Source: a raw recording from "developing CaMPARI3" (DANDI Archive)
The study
CaMPARI is a fluorescent calcium sensor that violet light converts permanently from green to red while calcium is high. Its fluorescence also dims reversibly when it binds calcium, the opposite sign to GCaMP. The authors expressed CaMPARI1 and candidate variants in mice with viral vectors and compared them by two-photon imaging of living visual cortex.

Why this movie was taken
It is one of many recordings for that comparison. Mouse phpV10-4 (P60, sex not known) received CaMPARI1 variant 10 by retro-orbital PHP.N-capsid virus. It was imaged at 950 nm, 140 µm deep by the recording's name, during visual stimulation of unstored type and timing. Left: fluorescence. Right: same area, dimming below each pixel's 85th percentile in the clip, in noise units (1 black, 10 white). The clip covers 0 to 59.6 s in 150 frames, each averaging 12 raw frames (about 0.4 s), smoothed in time and space. It is a 172x172 px crop of a 512x512 field, enlarged 2-fold; crop and excerpt were chosen using the authors' traces, not at random. Scale not recorded. Motion and bleaching are uncorrected; flickering mottle is noise, and movement, stray light or vessel shadows can also show.

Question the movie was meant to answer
Does this variant's fluorescence change locally during visual stimulation, and if so where and when?

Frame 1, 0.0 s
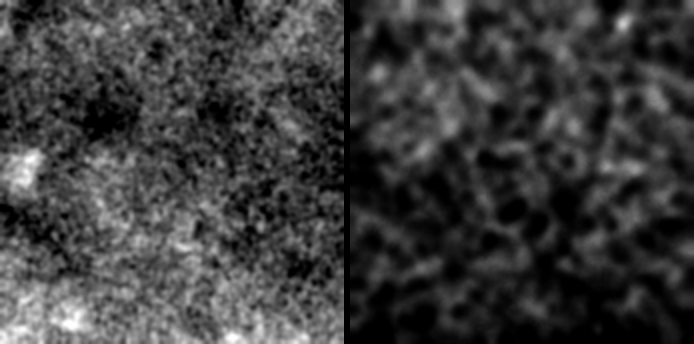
The tissue is the superficial visual cortex of a living mouse; at 140 µm it is probably upper layer 2/3, where neuron cell bodies sit within a dense neuropil of dendrites, axons and synapses. When visual input drives these neurons to spike, voltage-gated channels, and NMDA receptors at active synapses, let calcium in, and pumps and exchangers clear it over the following seconds. Variant 10 reports this inversely: calcium binds its calmodulin domain and the fluorophore dims, then brightens again as calcium falls. The recording tests that reversible dimming, which is separate from the permanent, violet-driven conversion.

At the start, the sensor labels the neuropil diffusely, with a few brighter patches near the edges that are probably strongly expressing cell bodies or parts of them. The darker gaps could be vessels, their shadows, or poorly labelled cells. The dimming map holds only weak, irregular mottle, somewhat stronger across one half of the field, with no compact spot shaped like a soma standing clearly above it. So no cell can yet be called active. The broad unevenness could be low-level neuropil calcium, but slow drift, movement or noise would look the same. Whether a stimulus is on is unknown.

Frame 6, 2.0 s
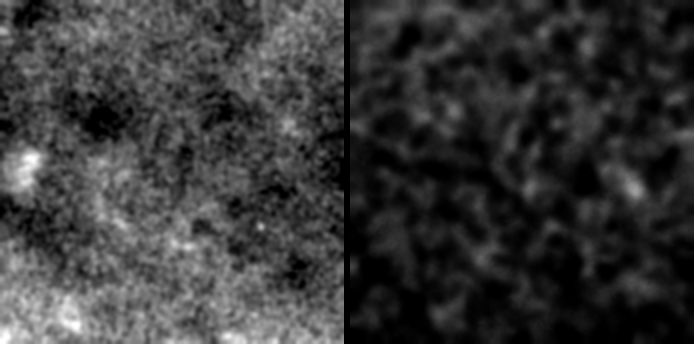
One small patch of tissue may be starting a calcium rise, while the rest of the field settles toward baseline. The patch lies in dimly labelled tissue away from the bright presumed cell bodies. Its sensor begins to dim at about 1.2 s and dims further through 2.0 s, as expected if calcium is entering faster than pumps clear it. It could be part of a weakly labelled soma or a cluster of active processes, since no cell outline matches it. The dimming is still modest, and smoothing links neighbouring frames, so noise or a slight shift remains possible.

The broad dimming in the upper half fades over the same two seconds. Neuropil calcium could be falling, but the first frames are also grainier, probably because less temporal averaging is available at the clip's start, so that early unevenness is weak evidence of activity. The brightly labelled presumed cell bodies show no clear dimming, so there is no sign of a shared response.

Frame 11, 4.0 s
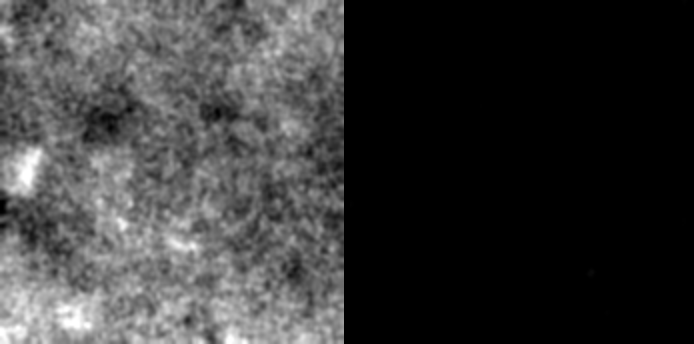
Light is being added across the whole field, so this brightening says little about calcium. It starts after 2.0 s, is nearly complete by 3.2 s and holds through 4.0 s, emptying the dimming map. Taken literally, calcium would be leaving the sensor everywhere at once as pumps and exchangers clear it. But a fall in calcium should brighten well-labelled tissue more than poorly labelled tissue, and here the rise is the same size in both, including the weakly labelled gap in the upper half. That is what a uniform light source does, plausibly the visual stimulus reaching the detector; such leakage is a known problem in two-photon imaging of visual cortex [PMC12119086].

The candidate patch is still darker than its neighbours at 2.4 s and matches them again by 3.2 s. This could be a brief calcium rise and its clearance, but dips this small also arise by chance elsewhere in the tissue, so it is weak evidence for either. The empty map does not show that neurons are silent, because the added brightness lifts almost every place above the level from which dimming is judged.

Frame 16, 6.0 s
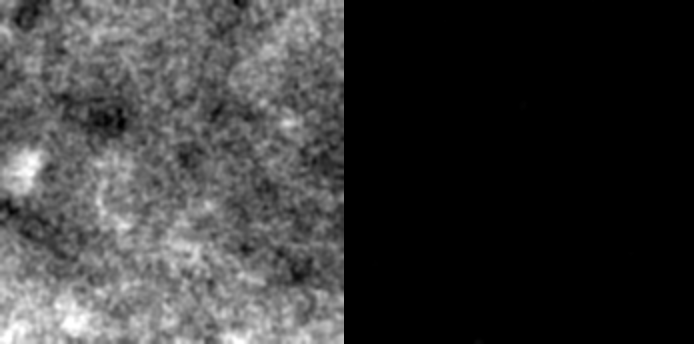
No local calcium response appears over these two seconds, and the field holds nearly the level it reached by 3.2 s. The dimming map stays nearly empty: its few specks are barely above black and fade or shift within a frame or two, too brief and small to be a soma's calcium rise and recovery. The earlier candidate patch does not return.

A plateau of about three seconds across well-labelled and weakly labelled tissue alike fits steady added light, possibly from a stimulus screen, better than calcium clearance in every cell at once. A modest calcium rise could still be hidden, because the added light leaves most of the tissue above its dimming baseline.

The presumed cell body at the edge stays bright. Small changes in the crispness of its border and of nearby thin processes are no larger than the image grain, and the tissue as a whole neither shifts nor loses focus, so they report neither calcium nor movement.

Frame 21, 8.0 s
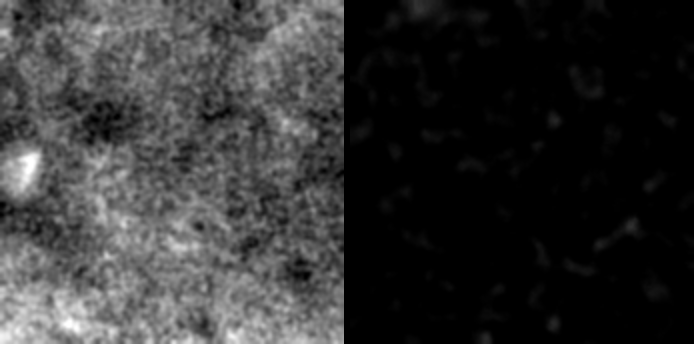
The added light is being withdrawn. The whole field loses brightness from about 6.4 s, most steeply between 6.8 and 7.6 s. For an inverse sensor this could mean calcium rising throughout the neuropil during a visual response. But weakly and moderately labelled tissue lose the same amount and only the best-labelled tissue loses a little more, so most of the fall is light, with room for a small contribution from calcium or bleaching. The bright period has lasted about four seconds, plausibly one stimulus presentation, though its timing is unknown. The field does not return to its starting level: at 8.0 s it still keeps over half of the brightness it gained, so some of the extra light remains or decays more slowly.

As the brightness falls, weak dimming reappears as scattered flecks. Two persist from 7.6 to 8.0 s: a patch at the upper edge and a short streak in the lower neuropil. The streak could be calcium entering a process, but it is faint enough to be noise. The presumed soma at the edge stays bright. No soma-shaped calcium response is established.

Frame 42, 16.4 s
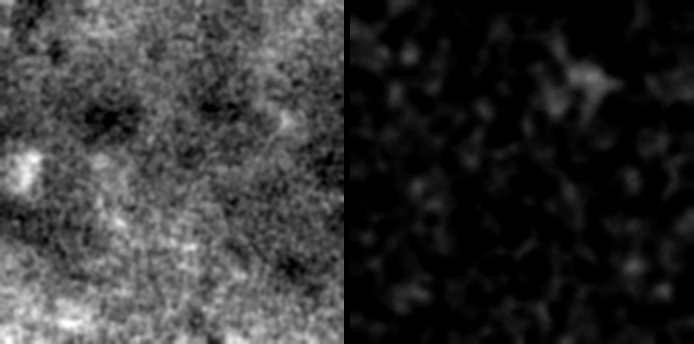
One probable neuron is dimming on its own, the first local change that clearly exceeds noise and a plausible calcium rise. It is a faint, rounded body in the upper tissue, about the size of a cell soma if the field is as wide as in a related CaMPARI study [PMC9871923], and it was a little brighter than the neuropil around it. Its dimming starts at about 14.4 s and deepens through 16.4 s, as expected if calcium enters faster than it is cleared and the sensor binds more of it. Nearby labelled processes keep their brightness and the tissue does not shift, so sideways movement is unlikely; a small change in depth or local blood volume remains possible. A faint fleck at this place at 8.0 s was within noise.

The field itself brightens again just after 10.0 s, stays bright until about 14.0 s and then darkens. The steps are much the same size in well and poorly labelled tissue, and this second bright period begins about eight seconds after the first, so periodic stimulus light is the likely cause. The neuron's dimming therefore starts about when the light ends and builds during the darker interval, which does not fit a simple response to light onset. The presumed soma at the edge shows no clear sustained dimming.

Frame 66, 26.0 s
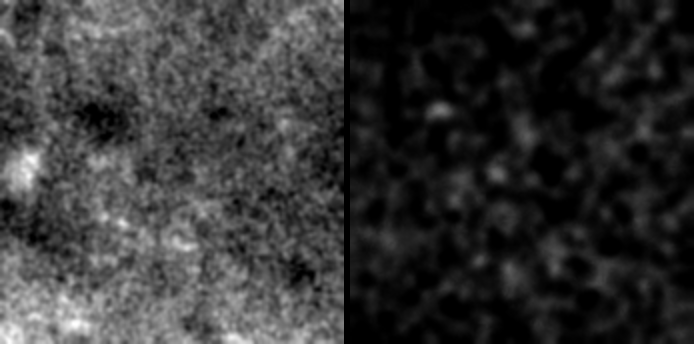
The dimming in the probable neuron is transient. It is deepest from about 16.8 to 18.4 s, when the cell nearly disappears into the surrounding neuropil, and the cell is back to its starting brightness relative to its neighbours by about 20.4 s. The episode thus lasts about six seconds, a plausible calcium rise followed by clearance through pumps and exchangers and release from the sensor, which is slow in CaMPARI1 [PMC6202339]. The field does brighten from about 19 s, but its neighbours gain that light equally, so the recovery is real. A second, much weaker dip at 23.2 to 24.4 s is about as deep as chance dips elsewhere, so a repeat is not shown.

A bright structure near the lower edge dims sharply from 23.6 to 25.2 s and is largely restored by 26.0 s. This is the other strong local dip so far. It could be a brief calcium rise in a labelled cell, but the tissue around it loses some definition and tissue beside the presumed edge soma dims at the same moment, so slight local movement through focus is at least as likely. A small spot at 26.0 s borders a weakly labelled gap and is no stronger than noise.

The third bright period, about 19.5 to 22 s, again follows the last by about eight seconds. The broader flecking at 26.0 s reflects the light's withdrawal, a slow decline of the whole field and some bleaching.

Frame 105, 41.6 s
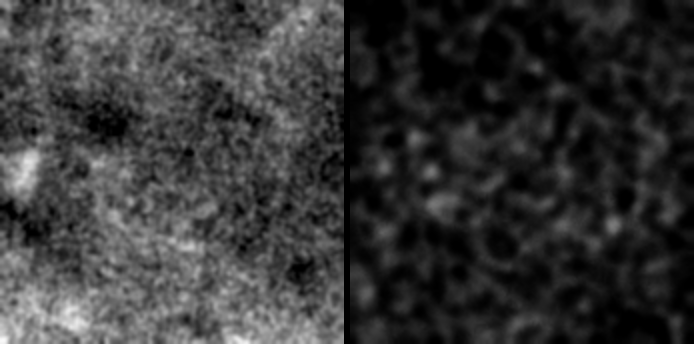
The tissue goes through two more cycles of added light, and no new local calcium response is established. The field is brighter from about 27 to 30.5 s, darker around 32 to 34 s, brighter again from about 35.5 to 38 s, and dark by 40.8 to 41.6 s with widespread flecks in the dimming map. The period stays close to eight seconds. The rise and fall are nearly equal in weakly and strongly labelled tissue, so periodic stimulus light remains the likely cause, and rhythmic neuropil calcium, which should follow labelling, can be only a small part. The mottle that survives even in the brightest phase, unlike at 4 to 6 s, reflects the slow fall of the whole field and some bleaching.

A patch in the lower neuropil dims from about 33 to 35 s, then recovers. It is among the stronger small dips, yet only just beyond what noise gives somewhere in the field, so calcium in a group of processes is possible but unproven. The probable neuron in the upper tissue shows only a faint dip near 33.6 s, far shallower than at 16 to 19 s. Flecks at 41.6 s are no stronger than noise, and the presumed soma at the edge stays bright.

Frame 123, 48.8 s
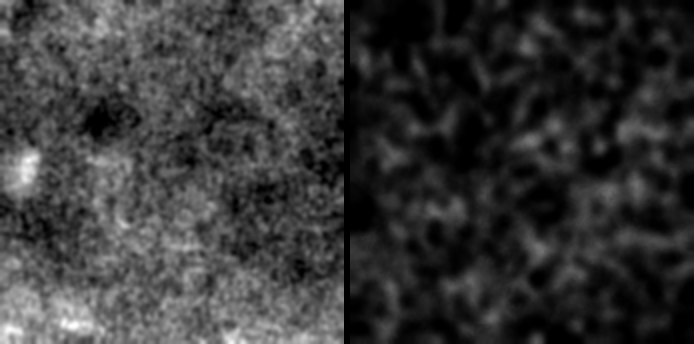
The tissue completes another bright-dim cycle of about eight seconds, and no cell shows a clear local calcium response. The field brightens over about three seconds until dimming nearly vanishes at 45.2 s, stays bright to about 46 s, then falls until dimming is widespread again at 48.8 s. The weakly labelled gap in the upper half lightens and darkens by about as much as the labelled neuropil, which favours periodic added light; calcium should change labelled tissue most. The gradual rise suggests a slow change in the light or in the tissue beneath it, though temporal smoothing contributes.

The two strongest flecks of 41.6 s part company: one fades at once, while the other, in the lower neuropil, lingers to about 43 s and is gone by 44 s. Another faint patch nearby dims at about 43 to 44 s and then recovers. Each is within the range of chance dips, so they are weak evidence of calcium in processes. The flecks at 48.8 s lie elsewhere, with no soma-like shape. The presumed soma at the edge stays bright, with no sign of a calcium rise.

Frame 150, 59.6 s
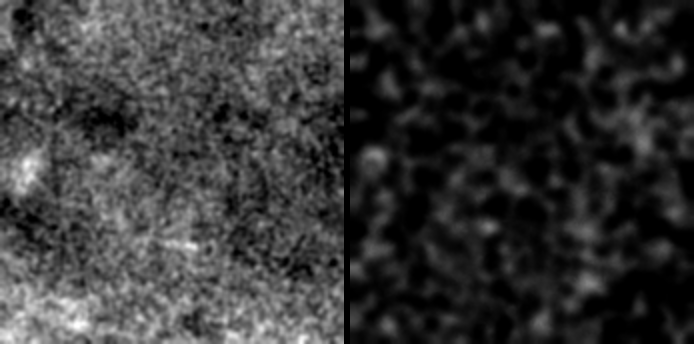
The tissue passes through another light cycle of about eight seconds, and no further convincing calcium event appears before the clip ends. The field is brightest at about 51.5 to 54 s, darkens by 55.6 s, stays dark through 58.4 s and begins to brighten again at 59.2 s. The weakly labelled gap varies with the neuropil by a similar amount, so periodic added light remains likelier than rhythmic calcium. Flecks within the neuropil change place between frames, unlike calcium persisting in one cell.

Part of the presumed soma at the edge shows dimming at 59.6 s, but this is not a new onset: the same part was flagged intermittently from about 52 s, most strongly near 55 s. The whole cell has become gradually fainter over the minute, as other brightly labelled tissue has, and its short dips are no larger than those of ordinary neuropil. Bleaching, made conspicuous by its strong labelling, explains this better than calcium.

Over the minute, the probable neuron in the upper tissue at about 14.4 to 20 s remains the best candidate for a local calcium rise. It dimmed strongly only once, beginning about when one light period ended, and no repeated, stimulus-locked response is shown.

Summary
In this superficial visual cortex, spiking and synaptic input should let calcium into neurons, where variant 10 binds it and dims; pumps and exchangers then clear the calcium and fluorescence recovers. The sensor labels diffuse neuropil, a few bright presumed somata and at least one fainter, rounded body that is probably a soma.

Two things change. The first is shared: the field brightens about every eight seconds, near 3 to 6.5, 11 to 14, 19.5 to 22, 27 to 30.5, 35.5 to 38, 44 to 46 and 51.5 to 54 s, on top of a slow decline. The rise is almost the same in the weakest and strongest labelled tissue, as added light would be and calcium should not. A shallower recording from the same mouse has the same cycle at the same times after its start, so an external clock such as the stimulus screen drives it.

The second is local. The faint rounded body in the upper tissue starts to dim at about 14.4 s, is darkest from 16.8 to 18.4 s, when it nearly merges with the neuropil, and recovers relative to its neighbours by about 20.4 s. The presumed soma at the edge fades slowly, as other bright tissue does, with no convincing calcium events of its own.

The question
Yes for a local change, no for a visual response. One soma-sized region dims once, for about six seconds, far beyond the dips found at other places and times. Nearby processes stay bright and the tissue does not shift sideways, so a calcium rise in a neuron is the likeliest reading, though not proven. A second strong dip, in a bright structure near the lower edge at 23.6 to 25.2 s, coincides with some loss of local definition, so movement is at least as likely there. The repeated dimming along the kymograph line, which crosses the edge soma, mainly follows the field's light cycle and slow bleaching.

Stimulus timing is not stored, but a related CaMPARI study used gratings lasting 4 s, separated by 4 or 8 s of grey, with residual screen light reduced by a filter [PMC9871923]. If the bright phases here are gratings, the neuron dimmed mainly in the interval after one, and no response repeats from cycle to cycle. Averaged over cycles, the field shows no calcium response that follows labelling.

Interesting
1. The probable neuron dims once, starting about when the light falls. It could be spontaneous activity, an off response, or a delayed response to one grating direction, drawn out by slow calcium release from the sensor. Blood-vessel changes can also alter fluorescence near vessels during visual stimulation, even of a calcium-insensitive protein [PMC12119086]. Confidence that a local dip occurred is high; that it was calcium, moderate. Averaging the full recording by stimulus direction, a z-stack and a calcium-insensitive control would test it.

2. The light cycle hides or mimics dimming across the whole field. In recordings from two other mice, from this variant and from variant 9, the field instead dims during the corresponding phases, most where labelling is strongest, as neuropil calcium would. Confidence that the cycle here is mostly added light is high. Recording with the laser blocked, or subtracting the signal from unlabelled vessels, would settle it and might uncover a small calcium response.

3. The lower bright structure loses brightness for under two seconds. It could be a short burst in a strongly labelled cell or a slip through focus. Confidence is low. Imaging neighbouring planes together, or a second, calcium-insensitive label, would separate them.

